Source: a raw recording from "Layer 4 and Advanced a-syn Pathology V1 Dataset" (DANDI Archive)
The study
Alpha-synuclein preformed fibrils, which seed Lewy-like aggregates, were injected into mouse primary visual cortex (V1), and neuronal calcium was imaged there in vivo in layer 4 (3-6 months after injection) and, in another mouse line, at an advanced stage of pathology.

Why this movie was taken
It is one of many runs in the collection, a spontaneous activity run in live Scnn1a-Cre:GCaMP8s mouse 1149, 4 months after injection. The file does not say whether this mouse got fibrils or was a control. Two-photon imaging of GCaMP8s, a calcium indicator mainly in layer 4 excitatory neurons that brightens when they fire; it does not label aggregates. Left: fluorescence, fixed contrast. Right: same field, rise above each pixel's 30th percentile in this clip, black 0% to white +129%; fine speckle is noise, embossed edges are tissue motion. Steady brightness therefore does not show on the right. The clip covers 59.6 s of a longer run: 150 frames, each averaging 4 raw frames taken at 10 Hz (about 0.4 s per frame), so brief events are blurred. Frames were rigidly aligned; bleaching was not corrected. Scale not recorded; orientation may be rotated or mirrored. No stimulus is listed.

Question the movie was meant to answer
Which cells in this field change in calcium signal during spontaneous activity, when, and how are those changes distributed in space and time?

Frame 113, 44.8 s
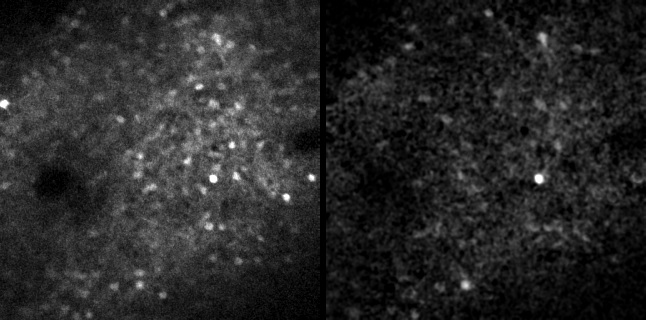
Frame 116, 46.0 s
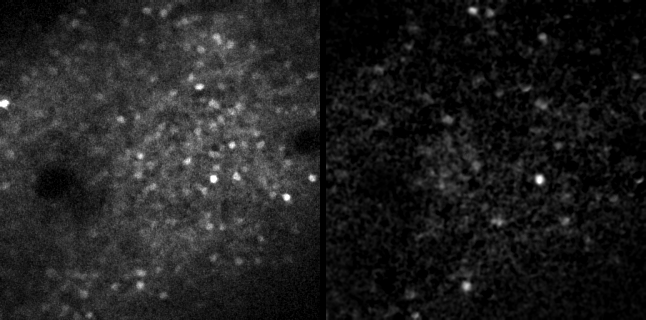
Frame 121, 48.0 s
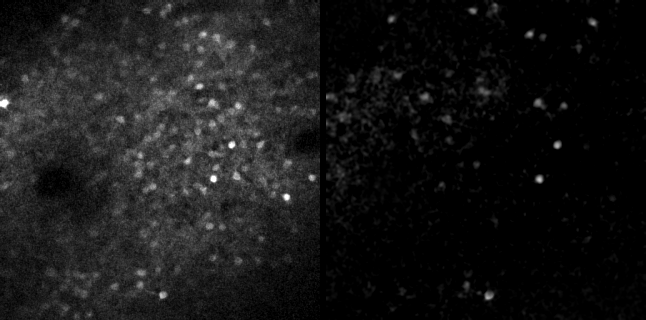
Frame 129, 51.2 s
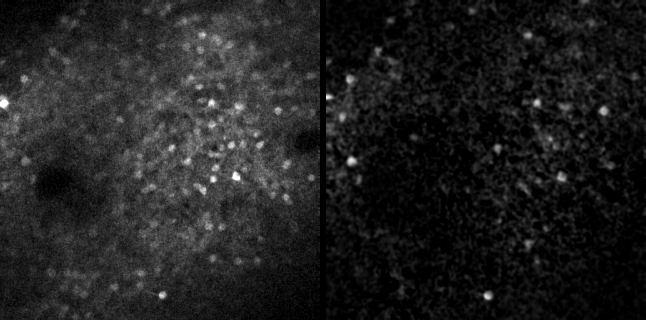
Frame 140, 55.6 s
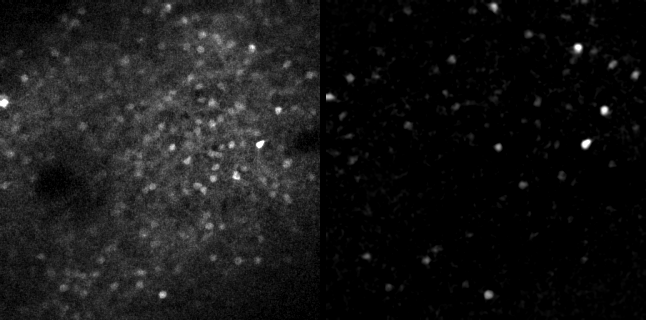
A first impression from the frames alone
Two steadily bright neurons dim together late in the clip. Both glow brightly in the fluorescence panel until about 45 s, then fade smoothly to roughly 30% of that level by the end, as noted, while nearby somata stay sharp. The percentile baseline hides this completely. The cells may have left a tonically high calcium state together, which would be an unusual slow change in spontaneous layer 4 activity. High resting fluorescence can also mark overexpressing or unhealthy cells, and local axial movement is not excluded. General bleaching should not act so selectively or start so late.

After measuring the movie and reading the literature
Two neurons leave a long high-calcium state
Two neighbouring brain cells that had glowed with high calcium for about 45 seconds dimmed over several seconds, about two seconds apart, as some other active cells in the field also do, and in another recording of the same mouse one of the two was dim and then became bright.

Two bright layer 4 neurons near the smaller vessel hold a high calcium signal for about 45 s and then go dim. Both of the two named cells do so. Above local background they end at 20% and 15% of their earlier level, or 35% and 30% raw, close to the first reader's estimate. The loss is selective: registration is stable, light also disappears from larger apertures, and eleven neighbours keep 75-107% of their raw signal. After background subtraction the neighbours range from 57% to 131%, and the local pattern weakens slightly at the end, so a minor focus change is possible. It cannot explain a loss of 80-85%. Pixels that never reach the display limit fall too, and averaging to 0.4 s cannot create a decay of seconds.

'Steadily bright' and 'together' need softening. One cell is clipped by the display and dips at 14-17 s, and both show rises above 40%. The right-hand cell leads by about 1.2-3 s, depending on the measure.

Large falls are not unique to this pair: 17 of 165 cells make one, and 8 of 215 show a long plateau and then a drop, these two included in both counts. Eleven good decay fits in other cells span 1.1-6.2 s, against 2.7 and 5.9 s here. Yet only 4 of 119 cells end as low, so the pair is at the strong end.

In another run of the same mouse, the left-hand cell is dim and then rises five-fold; its partner rises little and is never bright. A reversible state is therefore shown for one of two cells.

Whether they are linked is unsettled. On the plateau they are uncorrelated, and one in ten pairs of falling cells coincides as well. Against that, in the other run their slow changes correlate at 0.73, beyond all 130 time shifts tried. Other cells also fall at 44.8-48.8 s somewhat more than expected, 9 against 4.7, but not convincingly once every window is considered (p 0.07). A shared state change may contribute.

The best reading is the end of a long spell of sustained activity. That firing caused it is inferred and untested. The sensor's 200 ms half-decay implies that firing tapered or calcium cleared slowly. Ill or over-filled cells and a fibril effect cannot be excluded; injection status is unknown. No source paper was found. The nearest paper opened reports raised spontaneous activity after fibril seeding, without such plateaus in the passages read.

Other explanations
1. A shared network or brain-state change at about 45-48 s ends several spells. For: with A and B left out, 9 falls start in 44.8-48.8 s against 4.7 expected by circular shift (p 0.034 for that chosen window; p 0.07 for the largest count in any window). Against: the clip's start has as many, and other cells switch on at about 54 s. No behaviour is in the file. 0.35, and compatible with the best explanation.
2. Unhealthy or over-filled cells with slow calcium. For: centre-peaked rather than ring-like profiles (partly set by clipping in A), slow decay. Against: A changes between low and high across runs; B gives no such evidence. 0.15.
3. Alpha-synuclein effect: not testable, as neither injection nor aggregates are given. 0.05.
4. Axial movement: neighbours, registration, pattern and apertures argue against it as the main cause; the late slope of 0.87 and two neighbours at 57% and 72% net allow a minor part. 0.04.
5. Bleaching: unclipped cells (203,189) and (213,124) are flat, and A rises in the other run. 0.01.
6. Display and averaging: the clip flattens A's plateau, but never-clipped pixels fall too. Averaging four frames to 0.4 s cannot make a decay of seconds, though it hides spikes and fast dips. The 59.6 s excerpt hides when the plateau began and whether it returned. 0.01.

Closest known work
Nearest opened: PMC8643497 (passages): fibril seeding, spontaneous two-photon calcium in awake mouse layer 2/3 somatosensory cortex; more activity and synchrony, unaltered kinetics of isolated transients; it cites slower decay in an overexpressing mouse. Differs: layer, area, and no tens-of-seconds plateau in the passages read.
PMC11452489 (opened, passages): strong calcium signals arise from action potentials on plateau depolarizations; differs: culture, plateaus of about 0.2-2 s.
PMC10060165 (opened, passages): jGCaMP8s kinetics and earlier saturation; sensor only.
PMC9699699 (opened, passages): nuclear filling and occasional ultralong calcium signals with GCaMP overexpression; differs: those were cultured, virally expressing cells.
PMC5030095 (search abstract only): behavioural state alters mouse V1 layers 2/3 and 4.
Left as new: only this instance, two layer 4 cells with plateaus of 45 s or more ending within about 2 s.

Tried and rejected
Drift and focus (registration, pattern correlation, apertures): rejected as main cause. The sharpness measure in a check was confounded by cells switching on nearby and was replaced. Bleaching: rejected. Clipping as the source of the fall or of B's lead: rejected with never-clipped pixels. Full independence of the pair: not established, since the other run shows co-variation. The 5-month movie of this mouse does not contain the pair, judged by eye from the vessel.

